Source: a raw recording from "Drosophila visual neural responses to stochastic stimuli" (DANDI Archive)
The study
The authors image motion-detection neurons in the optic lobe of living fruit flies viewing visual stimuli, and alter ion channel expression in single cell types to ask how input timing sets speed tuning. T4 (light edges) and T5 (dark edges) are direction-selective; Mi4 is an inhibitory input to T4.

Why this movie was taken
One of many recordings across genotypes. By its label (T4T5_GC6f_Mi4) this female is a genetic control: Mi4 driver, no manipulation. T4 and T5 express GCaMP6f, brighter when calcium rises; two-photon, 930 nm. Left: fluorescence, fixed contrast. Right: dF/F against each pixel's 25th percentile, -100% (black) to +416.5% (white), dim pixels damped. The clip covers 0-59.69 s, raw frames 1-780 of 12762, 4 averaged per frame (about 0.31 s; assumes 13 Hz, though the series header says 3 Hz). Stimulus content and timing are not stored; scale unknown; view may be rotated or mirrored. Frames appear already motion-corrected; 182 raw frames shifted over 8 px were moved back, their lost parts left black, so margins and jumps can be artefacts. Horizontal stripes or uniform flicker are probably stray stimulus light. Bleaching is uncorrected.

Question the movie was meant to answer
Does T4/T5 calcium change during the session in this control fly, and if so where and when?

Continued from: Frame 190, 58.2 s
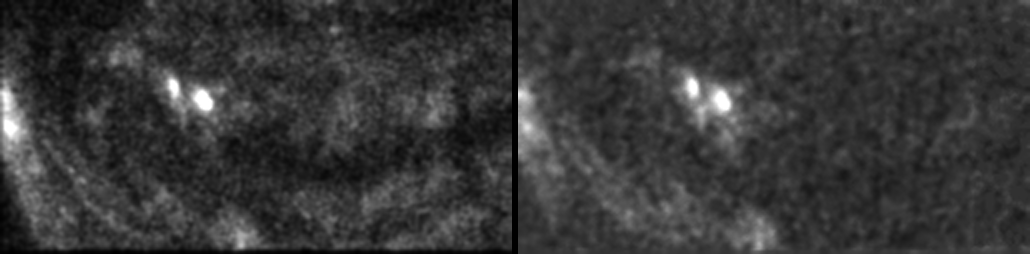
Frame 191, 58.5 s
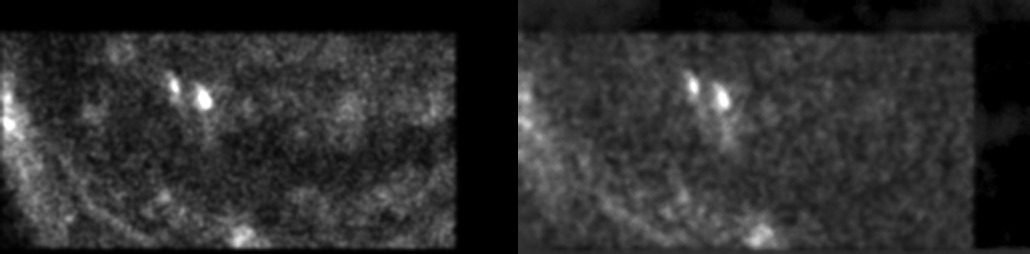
The few T4/T5 neurites firing since 57.5 s keep their calcium high but are past their peak. Both paired spots are smaller and dimmer than at 58.2 s, while the branch below one of them stays raised, as expected if drive is easing and GCaMP6f has begun to decay. The lower-margin cluster is still strengthening in a compact core, so activity is being handed on rather than simply ending. The presumed terminal bands show no dF/F response, so activity remains confined to a few neurites rather than filling a layer.

The large corrected displacement appears only now, after the spots had become intense. That order, and the spots keeping their place, favours calcium coming first; the fly may move in response to the same stimulus, or the motion correction may be misled by the bright spots. Smaller shifts leave no black margins, however, and the curved processes along the opposite margin were already visible at 58.2 s and remain so. An earlier small change in depth could therefore still contribute to the spots' brightness.

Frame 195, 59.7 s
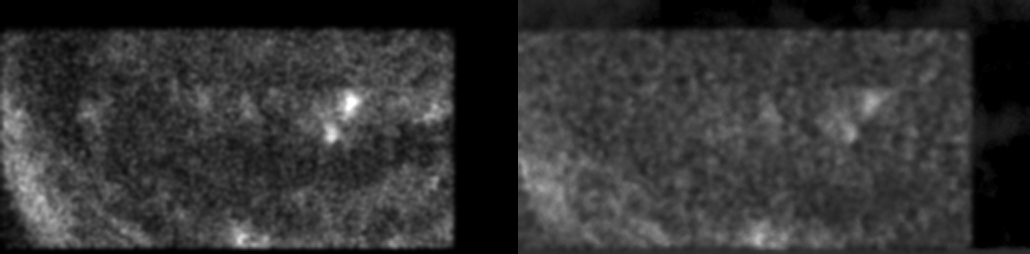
The T4/T5 neurites hand activity from the paired spots to the upper band, repeating the order of the bouts at 8.3 and 32.3 s. The spots and the branch below them weaken through 59.1 s, drop sharply by 59.4 s and have almost no dF/F left at 59.7 s, as expected if drive stops and GCaMP6f decays. Two adjacent foci in the upper band rise at 59.4 s and strengthen by 59.7 s, with a fainter site between them and the former spots. The lower-margin cluster stays active but below its peak; the lower band stays quiet.

In all three bouts the upper band follows the rise of the spots by about 1 to 2 s while the background glow builds. This strengthens the case for a repeating brightening stimulus, probably a light edge, driving retinotopically arranged T4 neurites. The correction shift stays nearly constant during this handover, favouring calcium. The bands do look clearer as the opposite margin's processes dim, so a small focus change may contribute. The clip ends with this response still under way.

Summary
T4 and T5 neurons compare signals from neighbouring visual points and respond to moving light and dark edges, so GCaMP6f should brighten where an edge drives them. Here they spent long periods near resting calcium, broken by five bouts of local activity. An even background glow, added equally to dense and dim tissue, probably reports stray screen light. It rose from about 8 to 12 s, 32 to 38 s and from 57.5 s, and fell from about 21 to 28 s and 46 to 52 s; every bout fell within one of these changes. In the three brightening bouts, paired spots fired first, then an upper-band patch about 1 to 2 s later, while the lower band stayed quiet. In the two dimming bouts (23.1-28 s and 46.8-53 s), activity crossed other sites and strongly recruited the lower band's oblique cluster, then a forked group beside it. Light edges driving T4 and dark edges driving T5 would explain this. When the glow was steady, low or high, the cells were nearly silent, apart from a modest lower-band rise at 14.5-17.2 s. Most sites faded within about one to two seconds as others took over, which fits edges crossing a retinotopic map. The bands are probably lobula plate layers, but this was not confirmed.

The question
The movie answers it largely for this clip. Local fluorescence very probably reports T4/T5 calcium rising in five bouts, with quiet between them (0.0, 21.2 and 44.9 s). The paired spots rise at 8.0, 32.0 and 57.5 s; the upper band at 10.2, 24.3-26.8, 34.2, 46.8 and 59.7 s; the lower band at 24.9 and 48.3-52.6 s. The best evidence for calcium is 48.0-53.8 s, when sites rise and fall without a large displacement; the same sites also recur in separate bouts, and in the spot bouts they brighten before the displacement. Without a stimulus log, the frames cannot show edge direction or speed, prove which sites are T4 and which T5, or measure speed tuning. The clip covers only the first 6% of the session, and its times depend on the assumed 13 Hz.

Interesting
1. Two spatial patterns alternate with the direction of the light change, each returning after about 24-25 s. Four other control flies show the same timing of background light, with local responses during the changes, so a shared stimulus is very likely. I am confident of that, and moderately confident that polarity separates T4 from T5 sites here. In another control the active sites grouped by stimulus cycle instead, so direction may change between cycles too. Aligning the full recording to the stimulus log, and showing each polarity and direction in random order, would test this.

2. A large corrected displacement accompanies part of every bout, usually with nearly the same offset. In the spot bouts it follows the spots, and resting landmarks stay aligned. The fly may move in response to the stimulus, or the motion correction may be misled by bright responses. I cannot tell which. Filming the legs while imaging volumes with a calcium-insensitive red marker would separate these.

3. Activity passes between sites in partly repeatable order, but foci near the resting clump fire together with the lower band's oblique cluster at 48.3 s. The clump leads the first dimming bout at 23.1 s but fires about 2 s into the second, at 48.9 s. Several edges or different motion directions may cross one retinotopic map. I am moderately confident. Mapping receptive fields with small moving bars, and labelling T4 and T5 separately, would test it.

